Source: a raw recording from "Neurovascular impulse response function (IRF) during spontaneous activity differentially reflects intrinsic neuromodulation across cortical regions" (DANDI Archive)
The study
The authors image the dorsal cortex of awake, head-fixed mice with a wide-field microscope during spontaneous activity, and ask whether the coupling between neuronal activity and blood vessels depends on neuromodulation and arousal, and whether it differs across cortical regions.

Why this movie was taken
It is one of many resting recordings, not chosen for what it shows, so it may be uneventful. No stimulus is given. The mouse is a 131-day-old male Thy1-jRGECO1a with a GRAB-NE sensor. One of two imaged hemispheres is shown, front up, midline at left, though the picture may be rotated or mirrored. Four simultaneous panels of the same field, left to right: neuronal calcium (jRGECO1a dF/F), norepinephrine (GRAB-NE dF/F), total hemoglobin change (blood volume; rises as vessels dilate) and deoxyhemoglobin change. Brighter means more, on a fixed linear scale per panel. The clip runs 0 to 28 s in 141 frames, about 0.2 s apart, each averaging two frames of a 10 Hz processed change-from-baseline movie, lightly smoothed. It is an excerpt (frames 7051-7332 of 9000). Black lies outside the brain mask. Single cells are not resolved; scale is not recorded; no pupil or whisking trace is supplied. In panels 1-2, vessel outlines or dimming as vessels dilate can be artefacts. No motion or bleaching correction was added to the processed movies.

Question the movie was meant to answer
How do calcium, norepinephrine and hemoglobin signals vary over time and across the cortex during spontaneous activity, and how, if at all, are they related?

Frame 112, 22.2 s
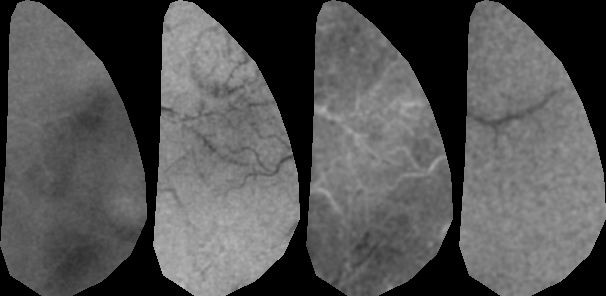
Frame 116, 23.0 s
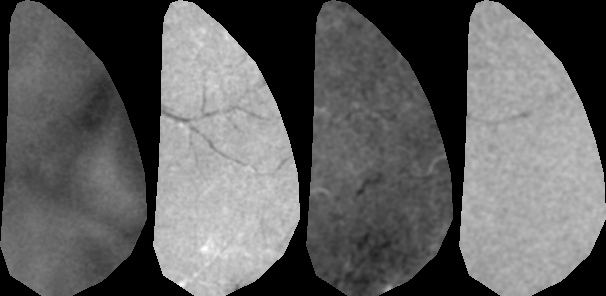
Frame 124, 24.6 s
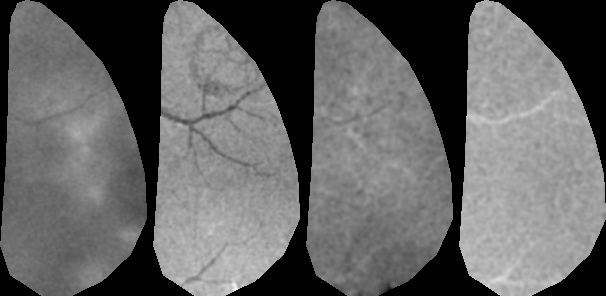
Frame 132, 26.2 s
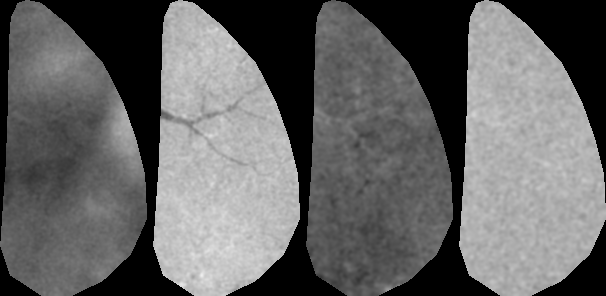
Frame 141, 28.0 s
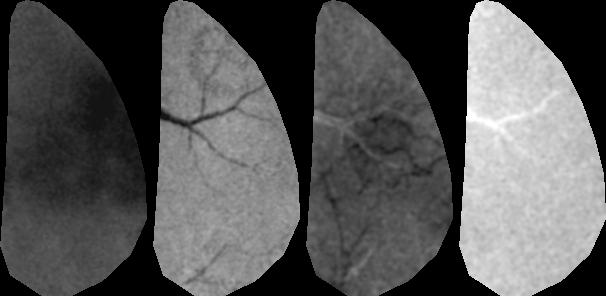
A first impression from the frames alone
Abrupt, sharply bounded silence of the formerly active territory, then narrowing of its arteries. Seen: at 26.4 s jRGECO1a drops in about one frame step to the bottom of the display over a large block that closely overlaps the territory active at 17-21 s. Total and deoxyhemoglobin show no matching block at that moment, so absorption is a poor explanation. Selected arteries lose total hemoglobin relative to tissue from 26.8 s, most clearly at 28.0 s, while the draining vein gains deoxyhemoglobin. Known: the indicator's decay limits how fast calcium signals fall, and reduced firing can lower flow. Inference: this looks like a synchronized regional DOWN state followed by negative neurovascular coupling, the inverse of the 16.6-18.4 s sequence. Norepinephrine-driven constriction remains possible because GRAB-NE was high up to 27.0 s.

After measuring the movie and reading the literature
Calcium drops suddenly; arteries were already narrowing
In one event in a resting mouse, neuronal calcium over a large patch of cortex fell suddenly to the clip's lowest level, but blood in nearby arteries had begun falling over a second earlier; in five other recordings only longer calcium drops were followed by a small loss of local blood volume, and artery narrowing was not detected.

Untestable here: whether the trough is a DOWN state (no electrophysiology) and whether it is in raw fluorescence (not supplied). The causal order came out against the reading, although weak negative coupling did appear.

At 26.4 s calcium across the medial-central and anterolateral cortex falls at least 2.8% in 0.2 s, the steepest fall of the clip, and hits the display floor. Hemoglobin changes little then, though the maps correlate at 0.51. The drop is real, but not a steady silence: it partly recovers at 26.8 s and renews at 27.0 s. Its crisp edge is mostly clipping of a gradient, and overlap with the 17-21 s territory is partial (IoU about 0.4).

Arteries do lose hemoglobin relative to tissue. Three of eight branches, all central-lateral, clearly pass their lowest values of the first 16 s; the medial-posterior branch does not. But artery contrast peaks at 25.0 s and 54% of its fall (38% in central-lateral branches) precedes the step. Calcium was sliding too, so a slower neural contribution remains possible; the abrupt drop did not start the narrowing. Venous deoxyhemoglobin also turned earlier, in a swing like previous ones.

I ran the reader's own test. Five other movies, five of five, gave 54 troughs. Of 51 with a full window, local blood volume fell after 34 (-0.06 +/- 0.06 uM); upward steps rose (+0.23 +/- 0.05, n 87). Against a flat null, 16 of 20 longer or deeper troughs were followed by lower volume (-0.15 +/- 0.06), graded with calcium. So ordinary coupling works downwards as well, weakly. Artery narrowing was not detected: 13 of 20 (-0.050 +/- 0.045). Some deeper troughs end activations, and events within a movie are not independent. The main event's -0.65 uM exceeds the roughly -0.1 predicted from that slope, is lower than 93% of other troughs, and began before the step.

Processing matters: display limits hide trough depth and sharpen its edge; two-frame averaging makes the fall look like one step; the clip ends before recovery. None invents the vessel-shaped loss, 78% of which lies on arteries. The norepinephrine panel mirrors blood volume (r -0.79), so constriction by norepinephrine cannot be judged.

I infer, for this single event, an ordinary deep trough on a vascular swing already under way, with a small coupling contribution. The nearest paper opened, PMC10592480, already covers resting calcium-hemoglobin coupling in this mouse line. The record's abstract covers coupling and norepinephrine generally; the paper was not found. Little is left as new.

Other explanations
1. Regional DOWN/OFF state causes the arterial narrowing (the reader's reading). For: right sign; 16 of 20 longer troughs precede lower local volume; late central-lateral narrowing; calcium had been declining from about 25 s, so a slower neural contribution is possible. Against: about half the narrowing (38% in the central-lateral branches) precedes the step; artery proxy 13 of 20, not distinguishable from zero; widest troughs (area >0.2) give +0.02 +/- 0.09, 9 of 14 negative. Lag models unstable (test r -0.96 to +0.90). A DOWN state needs electrophysiology, not available. About 15% as the main cause.

2. Post-dilation undershoot after 17-22 s. For: same arteries; undershoot is known. Against: a re-dilation at 25 s intervenes. About 10%.

3. Norepinephrine-driven constriction. For: GRAB-NE +0.2 to +0.5 at 26.2-27.0 s. Against: NE tracks HbT inversely throughout (r -0.79), so residual absorption is not separated; it falls to -1.5 by 28.0 s while arteries fall on. About 5%.

4. Correction, motion or illumination artefact in calcium. For: drop map correlates 0.51 with the HbT step map; raw fluorescence not available. Against: HbT step only -0.22 uM; spatially patterned, posterior cortex unchanged. About 5%.

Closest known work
Nearest: PMC10592480 (opened at passages): awake Thy1-jRGECO1a wide-field calcium plus hemoglobin, strong resting fluctuations, state dependence; it states that resting hemodynamics are largely predicted by excitatory activity. Same kind of preparation; passages read do not isolate troughs. Left as new: at most a trough-triggered average, small and expected from graded coupling.
PMC4922613 (opened at passages): awake mouse hemodynamics split into local neural and large global pupil-linked parts. Same idea as the favoured swing; visual stimuli, no calcium troughs.
PMC9876570 (opened at passages): awake regional deactivation (voltage) around hippocampal ripples; awake down state discussed and doubted. No vessels in the passages read.
PMC12604857 (opened at passages): post-stimulus blood-volume undershoot, lost without type-I nNOS neurons. Evoked, not spontaneous.
PMC4933561 (opened at passages): inhibitory neurons constrict arterioles through NPY. Optogenetic.
PMC11177117 (opened at passages): similar two-fluorophore microscope, undershoot, absorption correction, crosstalk.
PMC9722264 (opened at passages): slow-wave silent periods, mainly anesthesia; similar activity possible at awake rest.

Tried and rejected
- My first conclusion, that troughs have no blood-volume consequence at all: rejected by the added test. All troughs show none (-0.06 +/- 0.06, 34 of 51 negative), but longer/deeper ones do (16 of 20).
- Magnitude-matched comparison (relative excursion 0.5-1.5%): downward -0.02 +/- 0.09 (17 of 24 negative), upward +0.29 +/- 0.07 (n 32); mean sizes still differ (0.79 versus 1.39), so not fully matched.
- Lagged calcium-to-HbT models trained on 0-16 or 0-24.2 s: unstable, not used.
- Troughs earlier in the same clip: mixed artery changes (-0.13 to +0.46 at +1.6 s), too few.
- Floor-pixel counts across movies: partly circular because limits are set per movie; replaced by dF/F thresholds.
- Spatial match to the same mouse's movie: the block drops, but whole-map r is only 0.46 and other steps score higher; no claim of an identical recurrent map.
- First registration failed on a software argument after the trough statistics printed; repeated in a check.
- Not possible here: raw fluorescence, unbinned 10 Hz data, full recordings, field potential, pupil for this run.

